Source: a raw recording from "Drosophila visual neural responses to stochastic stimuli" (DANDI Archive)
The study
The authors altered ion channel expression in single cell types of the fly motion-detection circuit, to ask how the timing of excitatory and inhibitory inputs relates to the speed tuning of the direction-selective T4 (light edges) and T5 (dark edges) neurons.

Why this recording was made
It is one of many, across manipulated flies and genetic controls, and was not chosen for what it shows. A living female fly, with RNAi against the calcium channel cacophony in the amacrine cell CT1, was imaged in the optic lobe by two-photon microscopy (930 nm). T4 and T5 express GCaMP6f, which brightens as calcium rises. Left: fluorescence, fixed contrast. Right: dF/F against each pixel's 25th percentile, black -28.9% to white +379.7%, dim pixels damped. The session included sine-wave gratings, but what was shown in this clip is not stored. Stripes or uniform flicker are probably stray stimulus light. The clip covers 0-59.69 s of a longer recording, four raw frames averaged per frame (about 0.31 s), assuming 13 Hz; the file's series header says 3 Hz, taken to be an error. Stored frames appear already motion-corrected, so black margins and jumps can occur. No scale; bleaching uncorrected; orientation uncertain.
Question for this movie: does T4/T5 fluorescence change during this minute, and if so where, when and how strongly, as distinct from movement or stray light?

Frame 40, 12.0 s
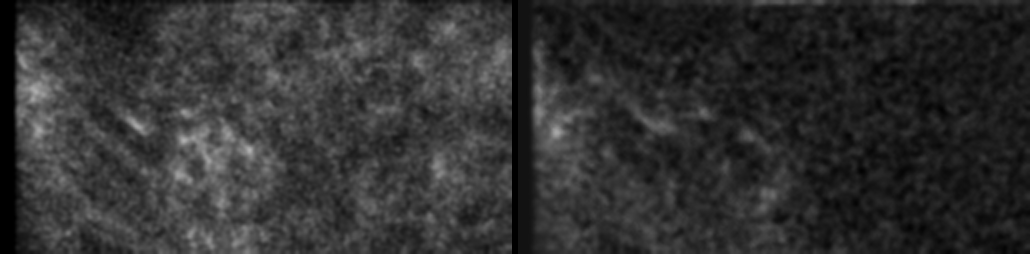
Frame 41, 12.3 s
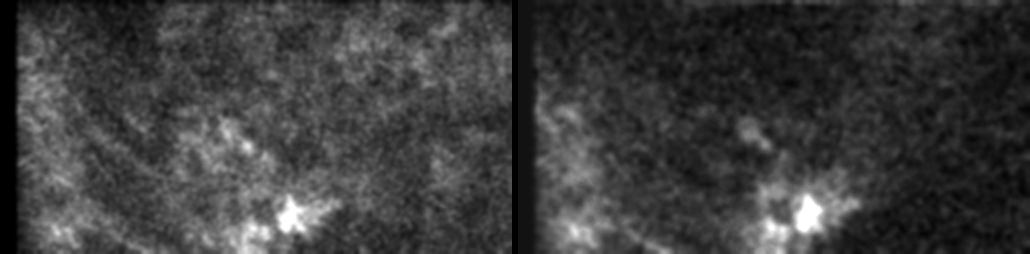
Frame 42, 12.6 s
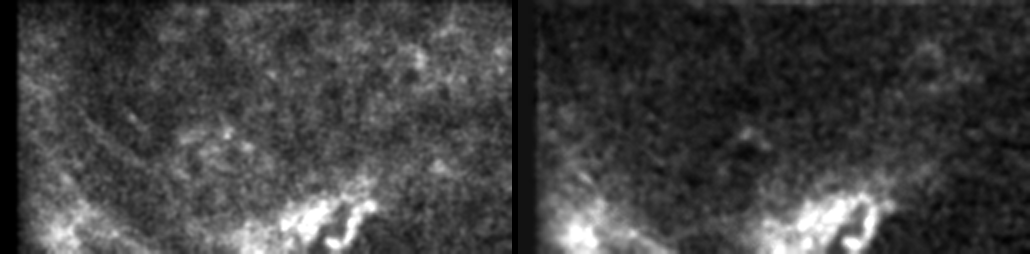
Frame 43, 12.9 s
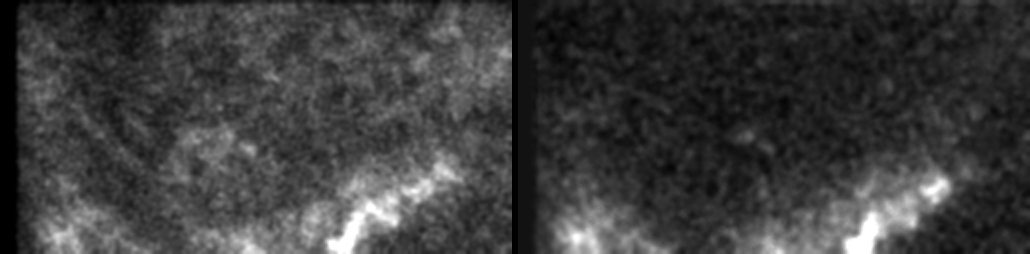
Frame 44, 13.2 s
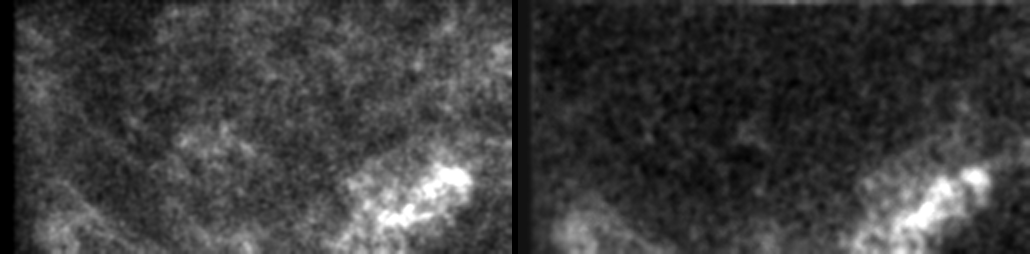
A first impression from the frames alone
Opposite-going waves use offset parallel strips, and the neuropil on their inner side stays silent: a possible layer 1 / layer 2 / vertical-layer order. Frames: at 12.3-14.2 s the active strip hugs the outer boundary and runs away from the clump. At 33-34.8 s a strip displaced toward the quiet neuropil runs the other way. The quiet neuropil beyond it is labelled and fairly bright at rest, yet shows no strong response all minute. Established: lobula plate layers 1 and 2 carry opposite horizontal directions, layers 3 and 4 vertical ones. Inference: the order from outside inward could be layer 1, layer 2, then layers 3/4, undriven by horizontal motion. The quiet zone could instead be another neuropil, background label or unhealthy tissue.

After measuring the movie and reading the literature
Opposite motion lights up neighbouring strips; third zone untested
In a living fly's motion-detecting brain region, two waves of activity running in opposite directions occupied overlapping neighbouring strips, as the known layers for opposite horizontal motion would; the tissue beside them stayed nearly quiet, but whether vertical motion would activate it could not be tested in this minute.

What could not be tested comes first. No stimulus log, layer marker, depth series or complete vertical sweep is available, so the layer names and the identity of the quiet tissue are inference.

The waves and strips are real. One wave ran rightward in frames 39-49 and another leftward in frames 108-117. The first lay on the outer side in 13 of 13 column bins, displaced by 20-23 px in odd and even frames separately; two halves of one wave differed by under 3 px. The strips overlap, sharing 1458 pixels. Masks drawn on odd frames kept their preference on even frames. Frame averaging and smoothing could blur the edges, but not create this displacement or opposite travel.

Two weaker waves followed the same travel directions. The rightward one prefers the outer strip in 9 of 10 columns. The leftward one does not significantly prefer the inner strip: 6 of 10 columns, with an interval that includes zero.

Three of five other flies show both opposite waves and the same strip order, including both control types. A fourth agrees in order but not in wave direction. The fifth has the reversed order in a different field, which counts against a general rule unless that image is mirrored. The claim is therefore limited to this movie and three others. The CT1 manipulation is not needed for it.

Poorly responding pixels brighten and darken twice in all six movies. That fits light and dark edges sweeping one way, then the other. Opposite directions in neighbouring strips are what lobula plate layers 1 and 2 would give, and a column-like fibre zone beside the outer strip in one control agrees.

The quiet zone is quiet, not silent. It rose 23% and 14%, about half of which persisted as a brightness step. A 3.5-7% residual is near the noise, yet its nearer half follows wave 2 (r=-0.92), perhaps spill from the strip. Two of three other flies measured are similarly quiet there; one responds. Layers 3/4, cell bodies and unresponsive tissue all remain possible. A fifth sweep starts near frame 186 and is cut off, so the excerpt itself prevents the deciding test.

The source's full text was unavailable. PMC8769539, which I opened, already shows opposite tuning in these layers with the same indicator and moving edges, and dorsal planes with hardly any vertical-layer responses. Nothing new in principle remains; this is a clear example of known biology.

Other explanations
1. Quiet zone is wholly or partly T4/T5 cell bodies (about 0.3). For: mottled, brighter at rest. Spatial scale did not separate it from the strips; not excluded.
2. Another neuropil, unresponsive tissue or background label (about 0.2). Two control flies show similar quiet, which speaks against damage in this fly only.
3. A dorsal plane poor in layer C/D responses, as in PMC8769539. Depth unknown, so not testable.
4. Faint order inside the quiet zone is spill from the active strip or scattered light (likely for the near half, wave 2), or weak real activity (not excluded).
5. Depth or lateral shift makes the offset (below 0.03). Against: landmarks, per-frame registration and three other flies. The within-movie order outer, outer, inner, inner does not itself exclude a single step.
6. CT1 cacophony loss causes it (below 0.03): seen in both control types.
7. Stray light makes the waves (below 0.02): it gives slow, widespread steps.

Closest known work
Nearest: PMC8769539 (opened). T4/T5 GCaMP6f axons in the lobula plate, ON and OFF moving edges, layers A/B tuned front-to-back and back-to-front, C/D up and down; dorsal planes 'hardly showed any layer C or D cell responses'. Differs: full direction mapping, known depth, no CT1 RNAi. Left as new: nothing in principle; only another example in this genotype.
PMC5047565 (opened): cardinal-direction maps in specific lobula plate sublayers, GCaMP5 and gratings.
PMC10614863 (opened): anatomy treating layers 1/2 and 3/4 as opposite pairs.
PMC5582866 (abstract only): four subtypes, four cardinal directions.

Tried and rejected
Rejected: shift as cause of the offset; stray light as cause of the waves; dependence on RNAi; complete silence of the inner zone and its universality.
Failed or not decisive: inner preference of the fourth sweep (my earlier averaged 25.9 vs 18.9% was carried by few columns); texture scale, never validated on known cell bodies; the fifth sweep, cut off by the clip's end.
Processing: averaging four raw frames, smoothing and the dF/F display could blur wave speed and widen strips, but cannot make two opposite travel directions with a 20-23 px displacement; the offset holds on odd and even frames separately. Fluorescence reconstructed from the left panel, not only dF/F, shows both strips. The panel is 8-bit with fixed contrast, so peak values may be clipped. The 60 s excerpt does limit the quiet-zone claim, since later sweeps are missing. A single plane cannot show what lies above or below.

